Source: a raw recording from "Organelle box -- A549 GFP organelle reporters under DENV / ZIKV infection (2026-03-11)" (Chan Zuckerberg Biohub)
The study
Live A549 human lung adenocarcinoma cells, each well carrying one GFP-tagged organelle marker, were imaged in 3D every 6 h on a spinning-disk confocal, with Dengue virus, with Zika virus, or uninfected (two replicate wells).

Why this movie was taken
It is one field of a systematic collection, not chosen for what it shows. It comes from well D2 (Zika virus), one of 9 fields; the same marker was filmed with Dengue virus (C2, 9 fields) and uninfected (A2 and B2, 17 fields). Left: GFP-tagged LAMP1, a lysosome marker, as a maximum projection that may not span the cells' whole depth. Right: label-free phase, one plane, reconstructed from brightfield. Four frames, at 0, 6, 12 and 18 h after the first; filming began a few hours after virus was added, dose not given. Scale 0.353 µm per pixel. GFP is shown at fixed contrast with gamma 0.7, and the brightest parts can saturate. Bleaching, drift and focus are uncorrected. No channel reports which cells are infected, and cells can move, divide or detach unseen between frames. Fields of one well may overlap and are not independent replicates.

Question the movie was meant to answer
In a well given Zika virus, do the LAMP1 signal and the cells' appearance in phase change over 18 h, and if so how, compared with uninfected wells?

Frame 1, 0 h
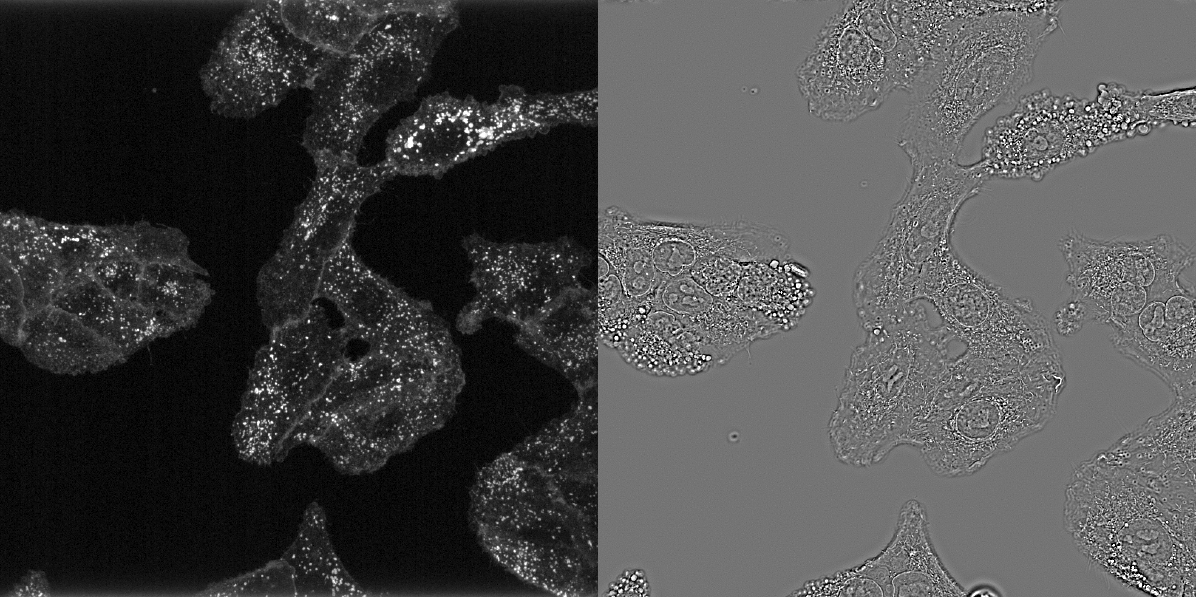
These A549 lung carcinoma cells grow as flat epithelial islands, and GFP-LAMP1 marks the membranes of their lysosomes and late endosomes, the acidic compartments that digest material from endocytosis and autophagy. From other work, Zika virus is taken up by endocytosis, fuses with endosomal membrane when the pH falls, and then replicates on remodelled ER, so it uses the route into this system before burdening the cell more widely. The experiment asks whether lysosome number, size, position or LAMP1 level, and cell form, shift as infection would proceed.

At this point most cells look healthy: they are well spread and joined to neighbours, with intact nuclei and nucleoli in phase. Their lysosomes are many small, separate puncta scattered through the cytoplasm, denser in some regions. LAMP1 also faintly outlines cell edges and contacts, as expected if some of the tagged protein passes through the plasma membrane, perhaps more so when overexpressed.

The cells already differ. One elongated cell holds enlarged, very bright LAMP1 bodies around its nucleus, and phase shows it packed with granules; parts of the leftmost island are also vesicle-rich. This could be stress, high expression or early infection; only a few hours after virus addition, ordinary variation between cells is just as plausible.

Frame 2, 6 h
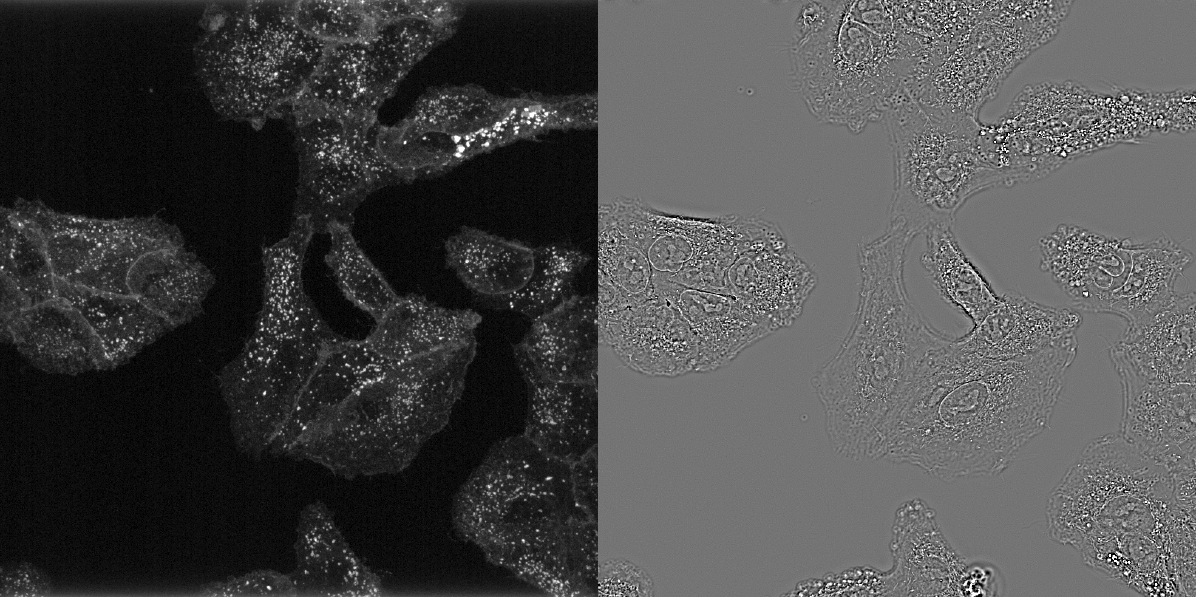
The epithelial islands rearranged over these 6 h while their lysosomes stayed mostly small and separate. In the central island, small gaps have given way to a larger opening, with a slender cell bridging its side; neighbours have probably crawled and pulled on shared junctions, as motile A549 cells do without virus. A few cells hold their LAMP1 puncta closer beside the nucleus, which dynein-driven transport or a change in cell shape could produce, but puncta across the field are no more clustered than before.

The elongated granular cell still holds enlarged, bright LAMP1 bodies, but they now lie mainly on one side of its nucleus rather than ringing it. A smooth LAMP1 outline crosses its other end, so a neighbour may overlap it there.

Vesicles seen in phase came and went in different cells. They have largely subsided in the leftmost island, whose cells remain joined, which weakens the idea that they marked progressive infection. Meanwhile a cell at the right-hand gap, flat and spread at first, has drawn in and filled with coarse vesicles along its free edge, and its nucleus now looks indented and lobed. Its LAMP1 puncta stay small, so the vesicles are probably not swollen lysosomes; contraction with surface blebbing would fit. No field-wide lysosomal response or cell damage is evident yet.

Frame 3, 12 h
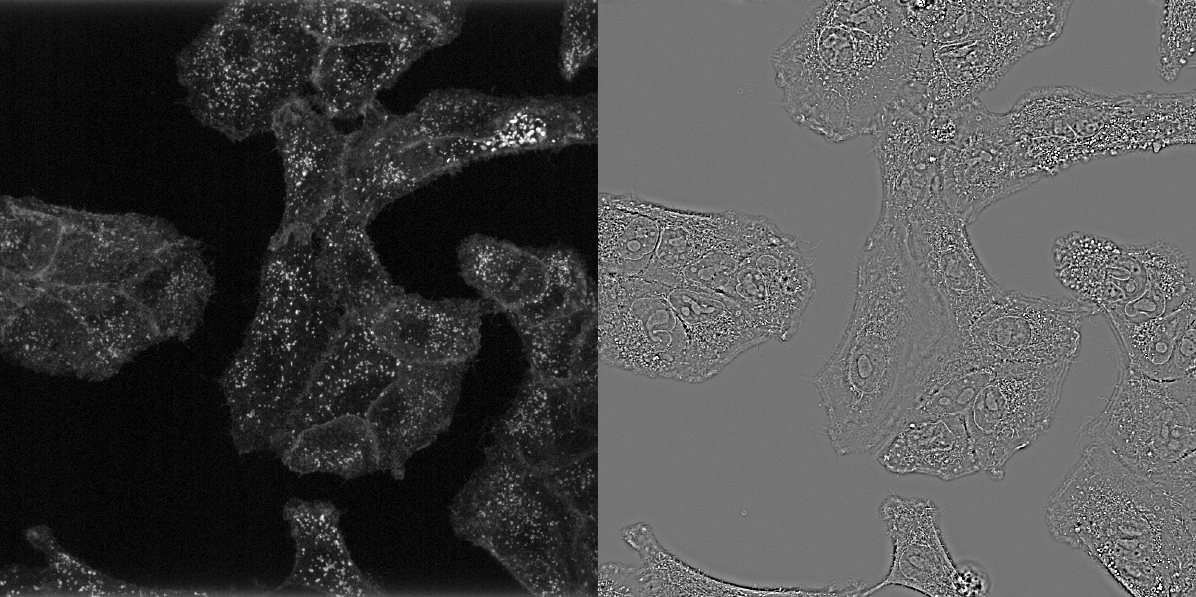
The central island has closed its opening: the slender bridging cell has broadened and spread against its neighbours, and at the island's side a cell edge now touches the adjacent island. Crawling and new adhesion probably did this, and cells that can still spread and join show no general collapse. At the island's lower end, two smaller cells lie where one large cell was, suggesting a division between frames, though a neighbour moving in is also possible.

The elongated cell has gathered its chain of enlarged LAMP1 bodies, which now extends about 19 µm instead of 29 µm. Inward transport along microtubules would do this, but a change in cell shape could too. The bodies have faded but remain much brighter than other lysosomes, so this cell's lysosomal state persists without spreading to its neighbours.

Elsewhere lysosomes stay small and separate. LAMP1 puncta have dimmed steadily since the start, most clearly in the leftmost island. Uninfected wells dim in the same way, so bleaching or cells spreading thinner explains it better than virus.

The vesicle-rich cell at the right-hand gap still has no matching large LAMP1 bodies, so its vesicles are probably not swollen lysosomes. Its nucleus is now deeply lobed, with small lysosomes gathered on the indented side, and a neighbour's nucleus is also indented. Force from the cytoskeleton could fold a nucleus this way. No clear Zika effect emerges.

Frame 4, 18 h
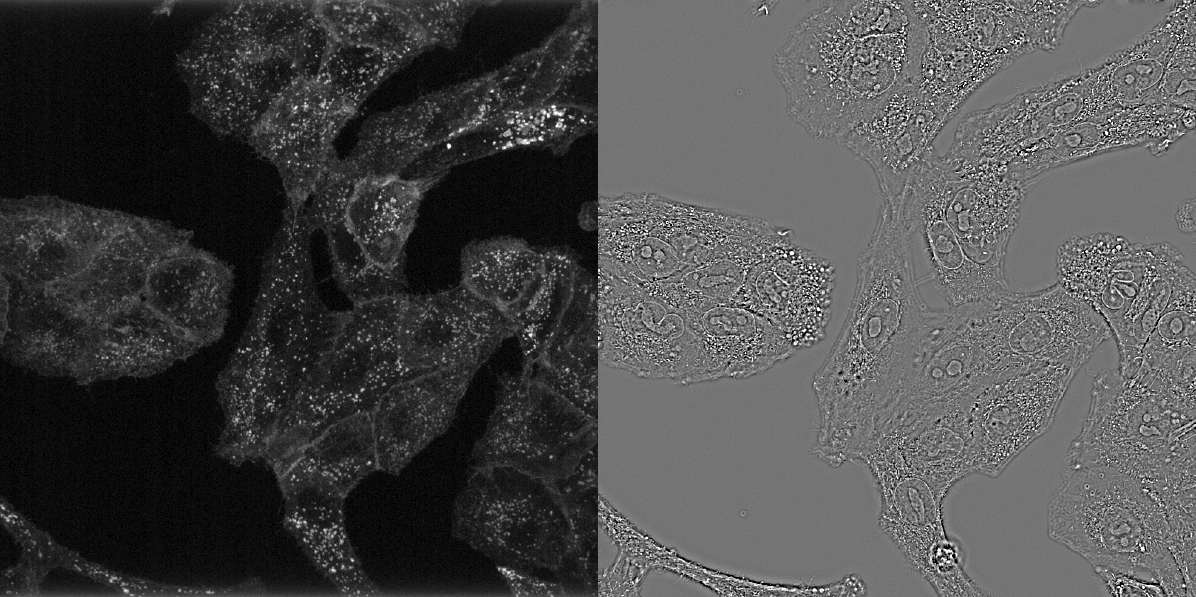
The epithelial islands keep remodelling their contacts. The central island has reopened a gap beside its long left-hand cell, with thin strands still bridging it, probably retraction fibres left as the cells pulled apart. Meanwhile its lower end has joined the cell below, and its right side now meets the vesicle-rich cell more broadly. At the upper junction, a compact cell with a strong LAMP1 outline and clustered lysosomes lies against, perhaps over, a neighbour; rounding or overlap could explain that outline without new LAMP1 synthesis.

The elongated cell's LAMP1 bodies have loosened, extending about 28 µm against 19 µm at 12 h, but nearly all still lie on one side of its nucleus. Their tightest packing was temporary; the ring seen at 0 h has not returned.

The vesicle-rich cell's nucleus now shows about three lobes fanning from one point beside the crowded cytoplasm. In other work Zika gathers cytoskeleton around the nucleus (PMC10766649), but milder clefts also occur in uninfected wells here, so this single cell cannot be called infected.

In the leftmost island, the tip cell again has prominent vesicles along its free edge, without matching LAMP1 bodies. In other work Zika can cause ER-derived vacuoles (PMC6971992), but uninfected cells here carry similar beaded rims with a scalloped LAMP1-marked border, so surface blebs or another virus-independent state are more likely. Most lysosomes remain small and dispersed, and their gradual dimming matches uninfected wells. This field gives no clear Zika response.

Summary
These A549 cells sort endocytosed and autophagic material into acidic compartments whose membranes carry GFP-LAMP1. At 0 h most cells were well spread and held many small, separate lysosomes, with faint LAMP1 along cell borders. The islands kept remodelling their contacts: the central one opened a gap by 6 h, closed it by 12 h, then reopened one and joined the cell below by 18 h. Crawling, junctional tension and new adhesion probably drove this. A probable division supplied smaller cells at its lower end by 12 h.

One elongated cell was exceptional from the start. Its enlarged, bright LAMP1 bodies ringed the nucleus at 0 h, lay to one side at 6 h, packed tightly at 12 h and loosened by 18 h without ringing the nucleus again; the pattern never reached neighbours. Vesicles in the leftmost island subsided by 6 h, just as a cell at the right-hand gap drew in and filled with them; they were prominent again at the left island's tip at 18 h. Most other lysosomes stayed small and dispersed.

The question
No Zika effect is detectable in this field. LAMP1 did change: typical puncta lost about 40% of their peak brightness over 18 h. Two other fields of the Zika well lost 29-34%, and three fields from the two uninfected wells lost 32-45%, so the dimming is not specific to virus; bleaching, focus or thinner, more crowded cells could cause it. Puncta became no more clustered. In phase, cell cover rose from about 53% to 72% of the field, as it also rose in uninfected wells, with no widespread rounding or loss. Vesicle-rimmed cells and cells with unusually bright lysosomes occur without virus too. In other work, A549 cells given Zika at one infectious unit per cell began to round only around 24 h (PMC9431523), near or after the end of filming. Infected cells are unidentified and only a few fields were compared, so a weak, late or single-cell effect remains possible.

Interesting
1. Vesicle-rich cells lacked matching large LAMP1 bodies, at the left island's tip (0 and 18 h) and the right-hand gap (6 to 18 h). Uninfected cells carry similar beaded rims with a scalloped LAMP1-marked border, so blebs are likely at the edges; lipid droplets or ER vacuoles could fit inside. Confidence is moderate for the mismatch, very low for a viral cause. Membrane, lipid and ER markers with Zika NS protein or dsRNA staining would separate these.

2. The right-hand vesicle-rich cell's nucleus became increasingly lobed, reaching about three lobes fanned from one point at 18 h, with lysosomes on the indented side. Inward cytoskeletal pull could fold it; flaviviruses can gather cytoskeleton near the nucleus (PMC10766649). It was already two-lobed or double at 0 h and milder clefts occur in uninfected cells, so confidence in a viral cause is low. Tubulin, lamin and dsRNA labels would test it.

3. The elongated cell's coarse granules became sparser in phase by 12 h, while its LAMP1 bodies stayed brighter than other lysosomes but faded along with them. It may have cleared some stored material; overlap with neighbours makes this tentative. Frequent 3D imaging with acidity and protease probes would test it.

4. A rounded body about 10 µm wide stayed beside the bottom cell, its rim in view at 0 h and its granular content from 6 to 18 h, apparently moving with the cell. It may be a dead-cell remnant stuck to, or being engulfed by, its neighbour. Confidence is moderate for attachment, low for engulfment. Membrane and annexin V labels in 3D would show whether it is enclosed.

